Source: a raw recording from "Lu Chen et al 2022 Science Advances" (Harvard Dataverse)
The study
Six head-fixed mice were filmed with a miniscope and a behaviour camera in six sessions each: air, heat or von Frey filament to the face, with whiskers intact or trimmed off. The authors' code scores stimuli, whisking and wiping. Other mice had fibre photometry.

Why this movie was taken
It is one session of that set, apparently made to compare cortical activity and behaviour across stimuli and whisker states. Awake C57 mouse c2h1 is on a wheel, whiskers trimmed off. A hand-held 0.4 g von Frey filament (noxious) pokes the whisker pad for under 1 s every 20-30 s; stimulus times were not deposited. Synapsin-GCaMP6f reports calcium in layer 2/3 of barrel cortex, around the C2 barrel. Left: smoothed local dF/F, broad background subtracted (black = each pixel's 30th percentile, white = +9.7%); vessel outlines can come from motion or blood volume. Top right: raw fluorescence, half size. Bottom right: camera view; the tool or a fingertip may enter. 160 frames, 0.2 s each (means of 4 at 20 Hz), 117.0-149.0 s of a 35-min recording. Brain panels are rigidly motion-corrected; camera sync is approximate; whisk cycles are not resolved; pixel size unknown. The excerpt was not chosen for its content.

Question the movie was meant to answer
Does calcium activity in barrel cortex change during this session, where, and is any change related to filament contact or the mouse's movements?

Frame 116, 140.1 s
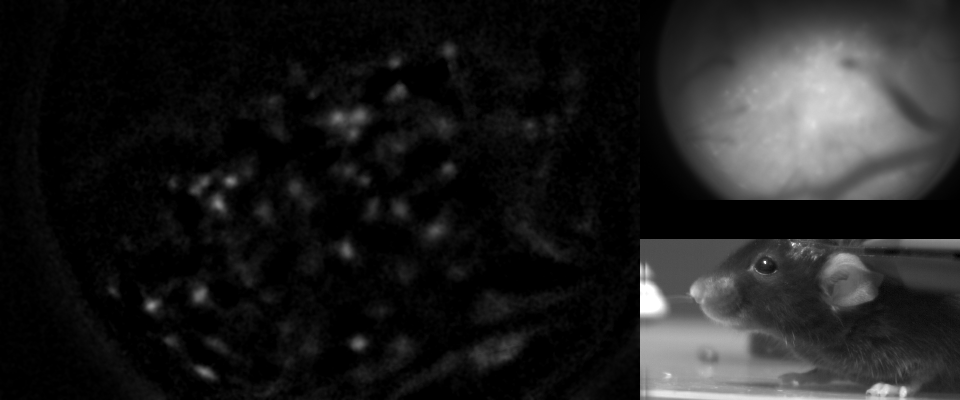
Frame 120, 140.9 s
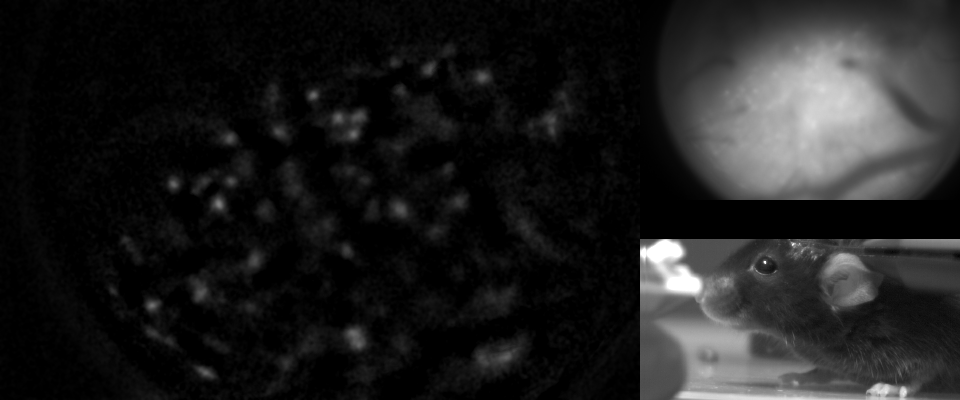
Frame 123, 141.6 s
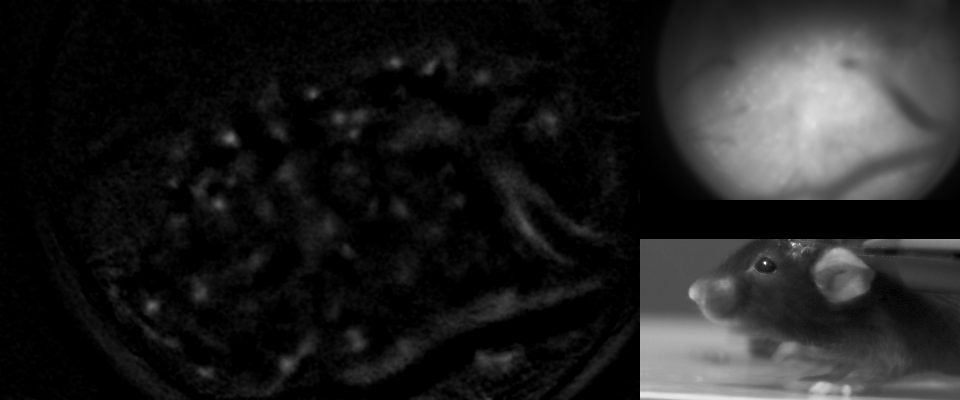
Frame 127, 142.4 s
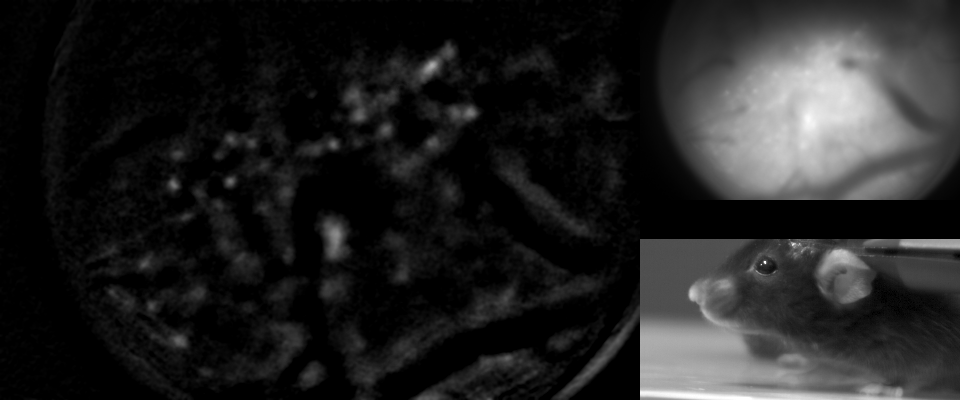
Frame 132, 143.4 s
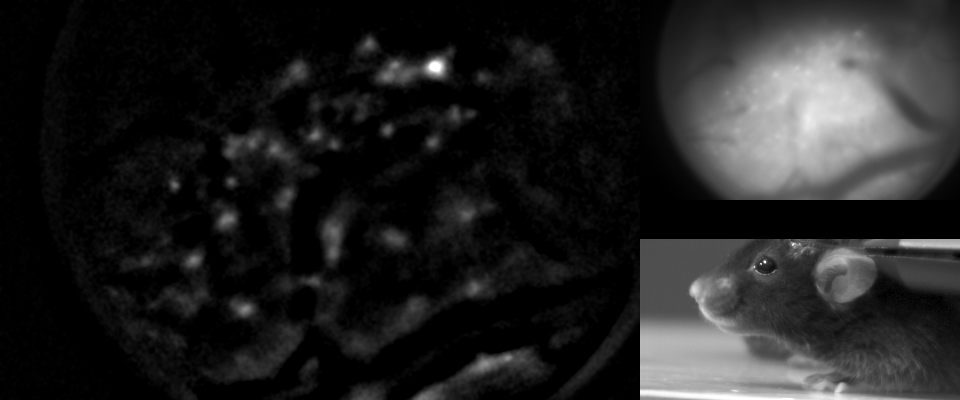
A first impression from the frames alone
Field-wide rise waits for the mouse's reaction, not for contact. By the notes' measurements, raw fluorescence stays within about 1% of its pre-contact level through roughly a second of apparent contact (140.1-141.2 s). It then climbs to about 10% by 142.2 s, once the eye narrows and the body moves. The first poke has the same order: 1-2% during contact, then up to about 15% near 122.6 s. Inference: in a trimmed mouse, the broad layer 2/3 signal reports reaction or arousal more than skin contact. Two trials, approximate sync and possible delayed nociceptive drive limit this.

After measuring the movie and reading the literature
Field brightening follows flinching in one mouse only
In one mouse, three of four pokes were followed by a 9-12% glow across the imaged whisker cortex once the animal flinched and ran, but only five of twelve pokes did this across four mice, and whether touch itself contributes could not be tested.

The test that would decide this, pokes with no reaction, cannot be run: all 12 pokes seen evoke movement. The cell-level test of a silent contact came out against it in one of four pokes: in poke 1, 23 of 155 spots rise before the body moves, more than in any of 74 quiet windows, although brightness was already ramping.

The first reader's numbers are right. In poke 2 raw fluorescence stays within about 1% over frames 116-121 and reaches 10% at 126, after motion starts at 121. Poke 1 climbs from about 5% to nearly 20% after motion at 19. But a second of contact is not shown in poke 2: the hand hides the nose, and the filament is first seen bent on the near-side pad at 121, when the eye and body already move. Poke 1 has 0.4-0.8 s of visible contact. The same mouse with whiskers intact gives a cleaner case, at most 0.8% during contact and +11.9% after movement, so trimming is not the reason.

The rule is loose. The field rises after movement in 5 of 12 pokes: 3 of 4 in c2h1, 2 of 8 in the other three mice. c2h2's second poke drives a strong reaction from rest without a rise; most failures are in mice already moving. Movement without a poke raises the field in 4 of 5 onsets, by amounts comparable to resting swings of about 6%.

The glow is not plainly neuronal. Poke 2 multiplies the whole image by 1.09, rim and vessels included, with 22 spots up and 16 down. The same gain-like pattern occurs at rest. Axial motion, out-of-focus neuropil and blood volume are all possible in a one-photon projection. Averaging to 0.2 s, uncertain sync and a 32 s excerpt with two pokes per movie limit the timing and the counts; rigid correction cannot remove axial motion.

What is seen: in c2h1, field brightening follows the startle. What is inferred: that it reflects movement or arousal. What is untested: its cause, its neuronal share, and any contact contribution. The nearest opened paper (PMC6565743) already reports run-related rises in layer 2/3 barrel cortex without touch; PMC5883328 reports the opposite sign in voltage. The source paper was not readable here. This is an ordinary confound: poke-aligned field averages in these sessions mix contact with flight.

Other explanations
(a) Delayed touch or nociceptive drive, plus GCaMP and averaging lag: about 0.22. FOR: every poke evokes a reaction, so the two are confounded; in poke 2 visible pad contact and reaction share frame 121; 23 of 155 spots rise during poke-1 contact. AGAINST: no excess in three other tested contacts; raw changes by at most about 2.4% in the clear contacts of poke 1, c2h1 intact poke 1 and c2h4 trimmed poke 1, which is within resting swings.
(b) Mostly non-neuronal (axial motion, optical gain, blood volume): about 0.15. FOR: near-pure gain, rim equal to centre, sharpness dip, few net cells in poke 2. AGAINST: smooth climb of 1 s and decay of 2-3 s; poke 1 recruits 41 up, 9 down.
(c) Chance overlap with the spontaneous swings: about 0.08. FOR: same gain pattern and +6-7% swings at rest. AGAINST: rises of 9-12% in c2h1 exceed them.
(d) Constant sync offset: cannot be excluded, but the sharpness dip and local-panel jump at the movement frames suggest one or two frames at most (inference).
(e) Specific to trimming: unsupported; c2h1 intact poke 1 shows the same order.

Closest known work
Nearest: PMC6565743 (opened). Two-photon imaging of L2/3 and L5 of mouse barrel cortex: running with whisking raises activity without touch, and about 32% of L2/3 neurons rise at run onset for several seconds. Same area, layer and head-fixed running; differs in having no noxious poke and in measuring cells, not one-photon field glow. What is left as new: only that the run follows a poke to the face in a trimmed mouse.
PMC9243138 (opened): whisker-pad noxious heat and 10 g von Frey; L5b responses peak when the filament bends; head-fixed mice run away and prior running masks the (behavioural) stimulus effect. Electrophysiology, stronger filament.
PMC5883328 (opened): voltage imaging finds only hyperpolarisation with arousal in barrel cortex, so this goes against reading the glow as simple excitation.
PMC13251989 (opened): separates stimulus from stimulus-evoked movement and arousal for cortical acetylcholine; different sensor and areas.

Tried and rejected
Frame repeats and saturation: rejected. Lateral misregistration: rejected, at most 0.25 px. An earlier coarse test missed the poke-1 contact excess because it started at frame 16 and had only three null windows (21 up); the full null replaces it. Dark-pixel eye aperture was unreliable; eye-box pixel change used instead. Tool-brightness trace fails when the tool enters elsewhere; contacts set by eye. No quiet null for c2h2, so its 14 up, 9 down of 67 at contact is uninterpretable. Pokes without reaction: 0 of 12.

